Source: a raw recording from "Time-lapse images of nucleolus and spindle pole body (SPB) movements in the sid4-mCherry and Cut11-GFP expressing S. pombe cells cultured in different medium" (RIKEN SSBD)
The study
Live Schizosaccharomyces pombe expressing Cut11-GFP and, according to the archive, Sid4-mCherry were grown in five media (YEA with 3% glucose as reference, YEA with 0.04% glucose, YEA with 3% glucose and NH4Cl, EMM, EMMG) to ask how nutrients affect movements in the nucleus. Each medium was imaged on a single day.

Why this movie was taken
It is one of several recordings of cells in YEA, 3% glucose plus NH4Cl (dose unknown). Single grey panel: Cut11-GFP (488 nm), marking the nuclear envelope. There is no red channel, so the nucleolus and spindle pole body have no marker of their own; cell bodies are only faint background. Spinning-disk confocal, 61 frames 30 s apart, 0 to 30 min after acquisition began; 0.16 µm per pixel, field about 82 µm wide. No stimulus during imaging is recorded; temperature and time in the medium are unknown. Each frame is a maximum projection of 41 planes 0.2 µm apart, lightly smoothed, at fixed contrast, so depth is lost and envelopes can look like mottled discs. No drift or bleaching correction. Three wholly black frames are missing files.

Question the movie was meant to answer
How do the position, shape, number and brightness of the labelled nuclear envelopes behave over 30 min in this medium, if they change at all?

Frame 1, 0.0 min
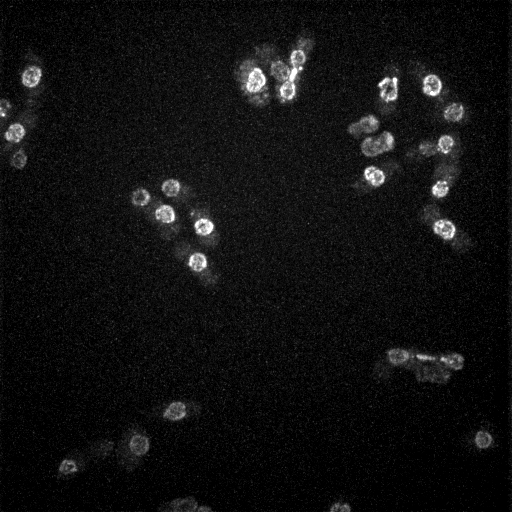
Each fission yeast cell carries one nucleus, which divides without the envelope being dismantled around the chromosomes. Cut11, a membrane-spanning nucleoporin, sits in nuclear pore complexes and, in other work, also gathers at the spindle pole bodies from prophase to mid anaphase to anchor them in the envelope (PMC5981266). Interphase microtubules normally push the nucleus about and keep it near the cell centre. In closed mitosis, an intranuclear spindle stretches the envelope into a dumbbell, whose thin bridge is then opened locally to release two daughters. The recording asks how these envelopes move, change shape and divide with ammonium added to rich medium; this movie alone cannot isolate ammonium's effect.

Most cells are probably in interphase, each with a single rounded, mottled envelope about 3 µm across, its patches consistent with uneven pore distribution seen in projection. Two cells appear to be in late anaphase: each has paired envelopes, about 5 and 9 µm apart, with a bright Cut11 bar between them. That bar fits pores gathered in the midzone of the nuclear bridge, which the wider-spaced pair has probably stretched further. One nucleus at the top of the right-hand group has an angular, knobbed outline of unknown cause. Two neighbouring bilobed bodies glow diffusely without a clear nuclear rim, and may be unhealthy or dead cells.

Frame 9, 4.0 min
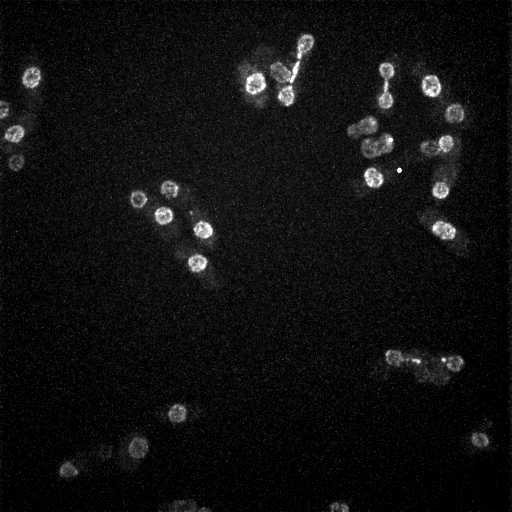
Three cells are now passing through successive steps of closed mitosis. The angular nucleus, whose shape had no clear cause, was probably entering anaphase: it lengthens by 1.5 min, narrows at its waist by 2.5 min, and by 3 min is a dumbbell with two small round daughters, now just under 5 µm apart and joined by a thin Cut11-positive bridge. An elongating internal spindle would do this without opening the envelope. Its bright side knob, gone by 3 min, remains unexplained.

In the upper cluster, the spindle has probably kept pushing, taking the daughters from about 5.3 to 8.8 µm (roughly 0.9 µm/min) while the bridge stays bright. The most advanced pair separates only about 0.5 µm more and stops by 2-2.5 min; its Cut11 bar then breaks into shorter pieces and dots. In other work, midzone pores are disassembled in order, basket first, to trigger local envelope opening and spindle breakdown (PMC8967992), which fits; Cut11 alone does not prove the bridge is cut.

A round nucleus beside the new dumbbell carries one bright Cut11 clump that becomes two spots by about 2.5-3.5 min. These could be separating spindle pole bodies recruiting Cut11 at mitotic entry, or just pore clusters.

The other nuclei keep their form, and the two diffuse bilobed bodies do not divide.

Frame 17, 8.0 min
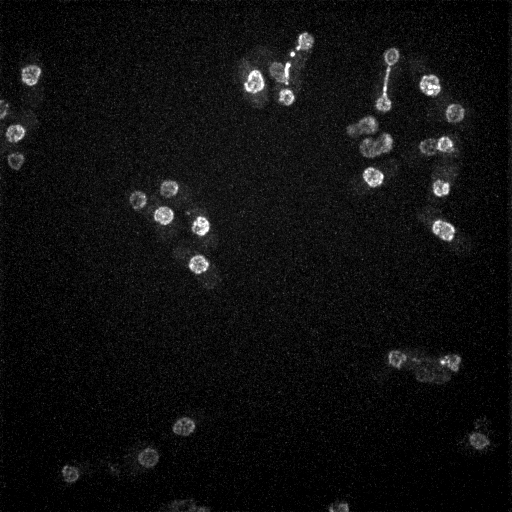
The three divisions are now leaving elongation and entering nuclear separation. The youngest pair still has a continuous Cut11-positive bridge. Its spindle probably keeps pushing, but more slowly as it lengthens: the daughters move from just under 5 to 7.5 µm apart, most quickly in the first two minutes.

In the upper cluster, elongation has stopped since about 5 min at 9.2 µm while the bridge breaks up. A gap opens beside the lower daughter by 7-7.5 min, the bar shortens and separates into segments and dots, and that daughter rounds up. This repeats the earlier sequence in the most advanced pair, supporting loss of midzone pores as an ordered step. In that oldest pair, the midzone remnant fades but a bright dot stays docked on one daughter, and the daughters draw about 0.8 µm closer, probably because spindle force has ended.

The nucleus beside the youngest pair is probably preparing for mitosis. Its two bright Cut11 spots become three by 6 min while it stays round. Two could be spindle pole bodies, but a third means that at least one is a pore or membrane cluster.

Two neighbouring nuclei at the lower left shift about 2 µm together by 5.5 min and then stay put, suggesting that their cells moved. The other nuclei flex modestly.

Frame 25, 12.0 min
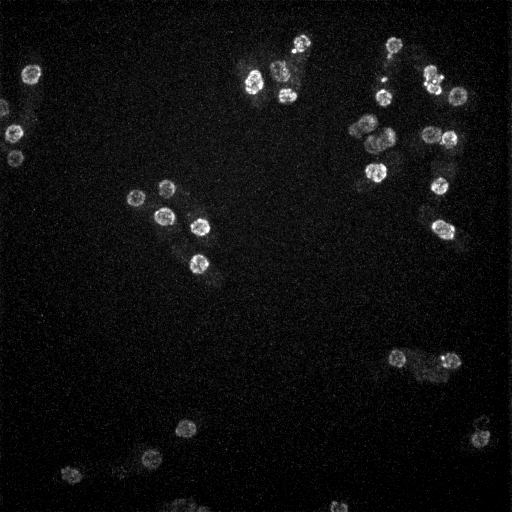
The two remaining late divisions are completing nuclear separation while another cell moves toward anaphase. The youngest pair's Cut11 bridge stays continuous until 10 min, has a gap by 10.5 min, and is reduced by 12 min to a dot near one daughter and a short tail on the other. Elongation has nearly stopped at about 8 µm, so bridge breakdown again accompanies the end of spindle lengthening. In the upper cluster, the midzone dots are lost or fade except one beside a daughter, and the daughters relax from 9.2 to about 8.5 µm, as the oldest pair did.

The upper-right nucleus with the bright spots is probably in mitosis before anaphase. Its spots merge around 9 min and are no longer distinct by 10.5 min, as bright knobs spread around its crumpled rim; by 12 min it lengthens and pinches to nearly 5 µm, probably as anaphase begins. The knobs recall the earlier angular nucleus. They may be excess membrane and pores: in other work this yeast expands its envelope at mitotic entry, before the spindle stretches it (PMC4728079).

Between 11.5 and 12.5 min several neighbouring nuclei shift the same way, by 1 to nearly 3 µm, suggesting whole cells moved.

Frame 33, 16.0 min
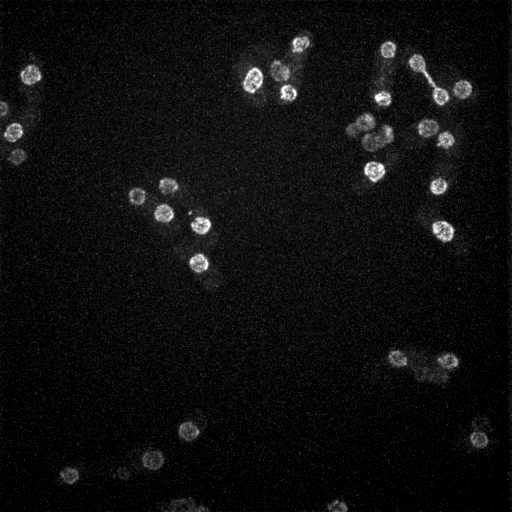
The newest mitosis has moved from a pinched nucleus into full spindle elongation, still within an envelope. The upper-right nucleus is a two-lobed body at 12.5 min and a dumbbell at 13.5 min. From 14 min a thin Cut11-positive bridge joins two rounded daughters. Their centres move from about 2.5 to 6.5 µm apart, at just over 1 µm/min after 12.5 min, so the spindle is probably still pushing steadily. The bright knobs are largely gone by 12.5 min, as in the earlier division. That fits surplus envelope or clustered pores being taken up as the surface stretches, though Cut11 cannot show this directly.

The three older pairs are finishing separation: their remaining bridge dots disappear or fade, and the daughters settle about 0.2-0.6 µm closer, extending the relaxation seen before. Faint streaks between the upper pairs may be dispersed Cut11.

Another nucleus at the right has a small edge dot from about 13 min but does not lengthen, so mitotic entry is unproven.

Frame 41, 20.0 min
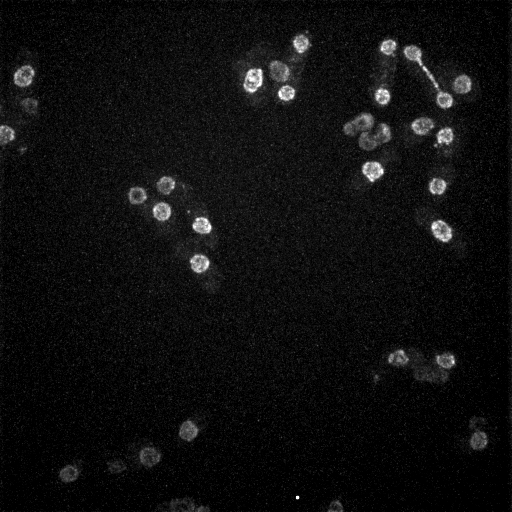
The youngest mitosis is in the last part of spindle elongation, with its nuclear bridge still intact. The upper-right daughters separate from about 6.4 to 9 µm, at about 0.7 µm/min up to 17.5 min and 0.6 µm/min afterwards, slower than the 1.1 µm/min of early anaphase. The earlier pairs stopped between about 8 and 9.5 µm, so the spindle is probably near its final length. The Cut11-positive bridge thins and becomes grainy but stays continuous, so midzone pore loss is not yet evident.

Relaxation has ended in the upper-cluster pair and its neighbour, which hold at about 8 µm, while the oldest pair draws a further 0.6 µm together. Interphase microtubules may now be positioning these daughters, but they are unlabelled.

The lobed nucleus below the diffuse bodies keeps changing outline without lengthening. An uneven outline alone therefore does not signal anaphase; microtubule pushing could produce it too. A nearby nucleus turns oval and pointed, also without dividing.

The left-edge nuclei shift about 1 µm together by 16.5 min. The smallest then shrinks and dims while a faint envelope appears beside the others, suggesting that these cells moved or tilted in depth.

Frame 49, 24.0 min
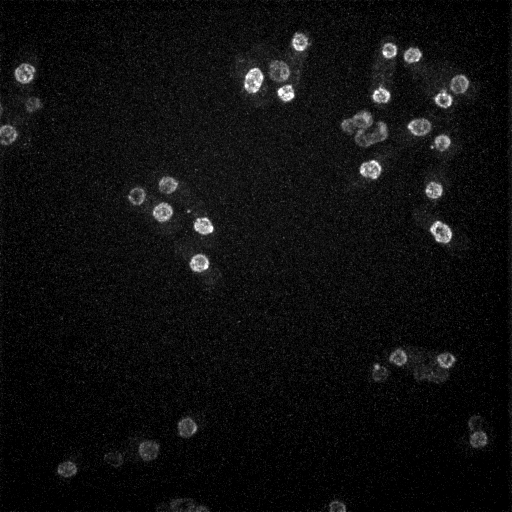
The youngest mitosis is now completing nuclear separation, the fourth in this movie to lose its bridge as elongation ends. The Cut11-positive bridge is continuous at 20.5 min and already has a gap at 21 min, while the daughters are still creeping from 9 to a maximum of 9.4 µm at 21.5 min. Here breakup therefore begins slightly before the spindle stops lengthening, rather than after it. The bridge is in segments by 21.5 min and beads by 22 min; by 22.5 min the middle is nearly empty, and by 24 min only a small cap remains on the lower daughter. Midzone pores probably disassembled within 2-3 min, with the remaining material perhaps drawn into the daughters as they rounded up. The daughters then move about 0.8 µm closer, as expected if spindle support has gone.

The neighbouring older pair also comes 0.6 µm closer, while the other two barely change, so post-mitotic spacing still fluctuates. The lobed nucleus below the diffuse bodies stretches briefly to 4 µm around 22 min, then rounds again, favouring reversible deformation over mitotic entry.

Beside the lower-right pair, a bright dot appears by 20.5 min and a faint envelope around it from about 22 min, probably because a cell moved into the imaged depth.

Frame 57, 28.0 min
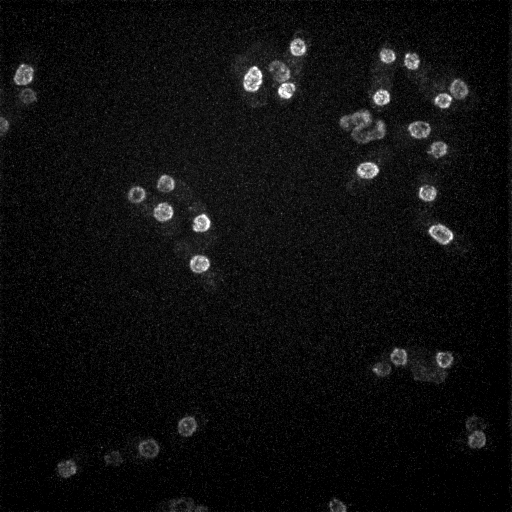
The last division has finished separating at the envelope, and no new one is evident. The youngest daughter keeps a small Cut11-positive tip facing the old bridge until about 26 min, then rounds up, so this bridge remnant was probably absorbed or dispersed. Its pair closes from about 8.6 to 8.1 µm. The older pairs also come nearer, by 0.3 and 0.6 µm in two and by 1.4 µm in the upper cluster. There, the upper daughter does most of the moving between 25.5 and 27 min and becomes a teardrop with its tip toward its sister at 26-27 min, then rounds again. A local force therefore probably acts on this envelope; a tip that leads the movement suggests a pull or tether in front more than a push from behind. Such late movement is hard to explain by spindle loss alone. Interphase microtubules are one candidate and actin cables another, since they move fission yeast nuclei in other work (PMC8015250); slight tilting of cells could also shorten projected distances.

The bright nucleus at the lower end of the right-hand group becomes pointed by 25.5 min, reaches about 4.6 µm at 26-26.5 min and is shorter again by 27 min. It has no waist or bridge, which favours reversible deformation, though early mitosis remains possible. The lobed nucleus again alternates between round and oval.

Two left-edge nuclei shift together by about 1 µm between 26 and 27 min, suggesting moving cells.

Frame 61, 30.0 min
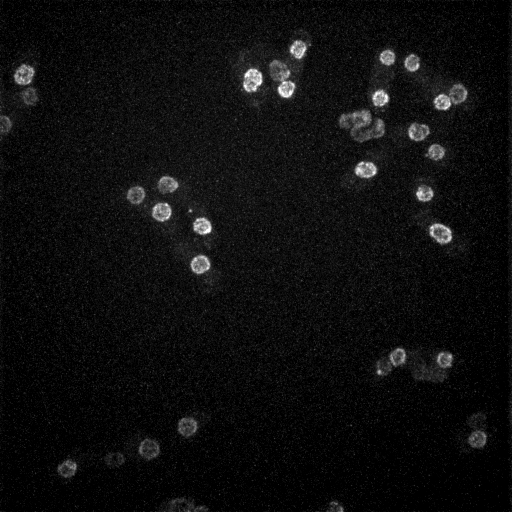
The nuclei end the recording in post-mitotic or interphase behaviour: the envelopes keep flexing, but no new spindle-driven elongation or nuclear bridge appears. The bright pointed nucleus at the lower end of the right-hand group is a blunter oval by 30 min and slightly shorter than at 28 min. This favours reversible deformation, perhaps by microtubule pushing, over anaphase, though an earlier mitotic stage cannot be excluded.

The large bright nucleus in the upper cluster becomes notched and unevenly two-lobed by 29.5-30 min without lengthening, and the nucleus below the diffuse bodies gains a shoulder by 30 min. Either could be ordinary flexing; the recording ends too soon to tell.

The upper-cluster daughters come about 0.5 µm closer, while the other separated pairs barely move, consistent with separate nuclear positioning in each cell. All eight daughters of the four divisions still have compact Cut11-labelled envelopes. The movie alone cannot attribute any of this to ammonium.

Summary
Fission yeast divides its nucleus without dismantling the envelope. A spindle inside stretches the envelope into two lobes joined by a thin bridge, which is later lost. Cut11-GFP shows four nuclei at different stages of this sequence. Two were already in late anaphase at 0 min. An angular nucleus became a dumbbell by 3 min. An upper-right nucleus gathered bright Cut11 spots (one clump at first, three by 6 min), then knobs around its rim (10-11.5 min), pinched at 12 min and was a dumbbell by 13.5 min. Where elongation was visible, daughters separated at up to about 1 µm/min or slightly more, slowed, and stopped near 8-9.5 µm. The bridge broke into segments and dots as elongation ended, over about 2-3 min in the last division (21-24 min), probably as midzone pores disassembled. The daughters rounded up and drifted closer, probably first because spindle force ended and later through cytoskeletal positioning; spindle, microtubules and actin are all unlabelled. All eight daughters kept compact envelopes to 30 min. The other nuclei mostly flexed reversibly or moved with their cells, and no further division became evident.

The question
The movie answers this partly. Most envelopes kept their position and rounded shape, with small flexing and some shared shifts that suggest moving cells. Large, directed changes came with mitosis: compare 0, 8 and 16 min for elongation and bridges, and 24 and 30 min for separated daughters. Division produced two nuclei from each of two that were single at the start. Faint envelopes appeared later at the left and lower right, and a small one at the left faded out, probably as cells entered or left the field or imaged depth, so simple counts mislead. Cut11 brightened locally in bridges, then disappeared there; twelve tracked non-dividing nuclei dimmed by about 15% (median; range 4-26%) over 30 min, which fits bleaching more than a loss of pores. Projection hides depth, and no effect of ammonium can be inferred from this movie.

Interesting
1. Bridge breakdown came close to the end of elongation in the divisions seen through this step. In the upper cluster, separation levelled off about 2 min before the first gap (5 and 7 min); in the next division it had slowed before the gap at 10.5 min; in the last the gap opened at 21 min while the daughters still crept apart until 21.5 min. Midzone pore disassembly may be timed to late elongation, but breakup need not wait for a full stop. I am fairly sure of the timing, not of the cause. Image Cut11 with labelled tubulin and a nuclear-import reporter, in wild type and in *les1* or *imp1* mutants.

2. Two nuclei carried bright knobs just before or during early elongation (0 and 10-12 min), and these were later lost. Another recording in this medium and one in reference medium without added ammonium show three more nuclei becoming knobbed for several minutes before anaphase, so this is probably a usual pre-anaphase stage in this strain rather than an ammonium effect. The knobs could be spare envelope or pore clusters used as the surface grows, as fission yeast expands its envelope at mitotic entry (PMC4728079); some spots could be spindle pole bodies recruiting Cut11 (PMC5981266). Confidence is moderate for the timing and low for the identity. Label membrane lipid, a spindle pole marker and another nucleoporin, and measure surface area in 3D.

3. Daughters continued to approach long after separation, most clearly in the upper cluster (8.4 to 6.5 µm, 24-30 min), where one daughter became a teardrop pointing at its sister (26-27 min). This could reflect repositioning by microtubules or actin cables, or a remaining tether. The approach is clear in projection, but the cause is uncertain because cell tilt could contribute. Track it in 3D with cell outlines, tubulin and actin, and add a microtubule-depolymerising drug after separation.

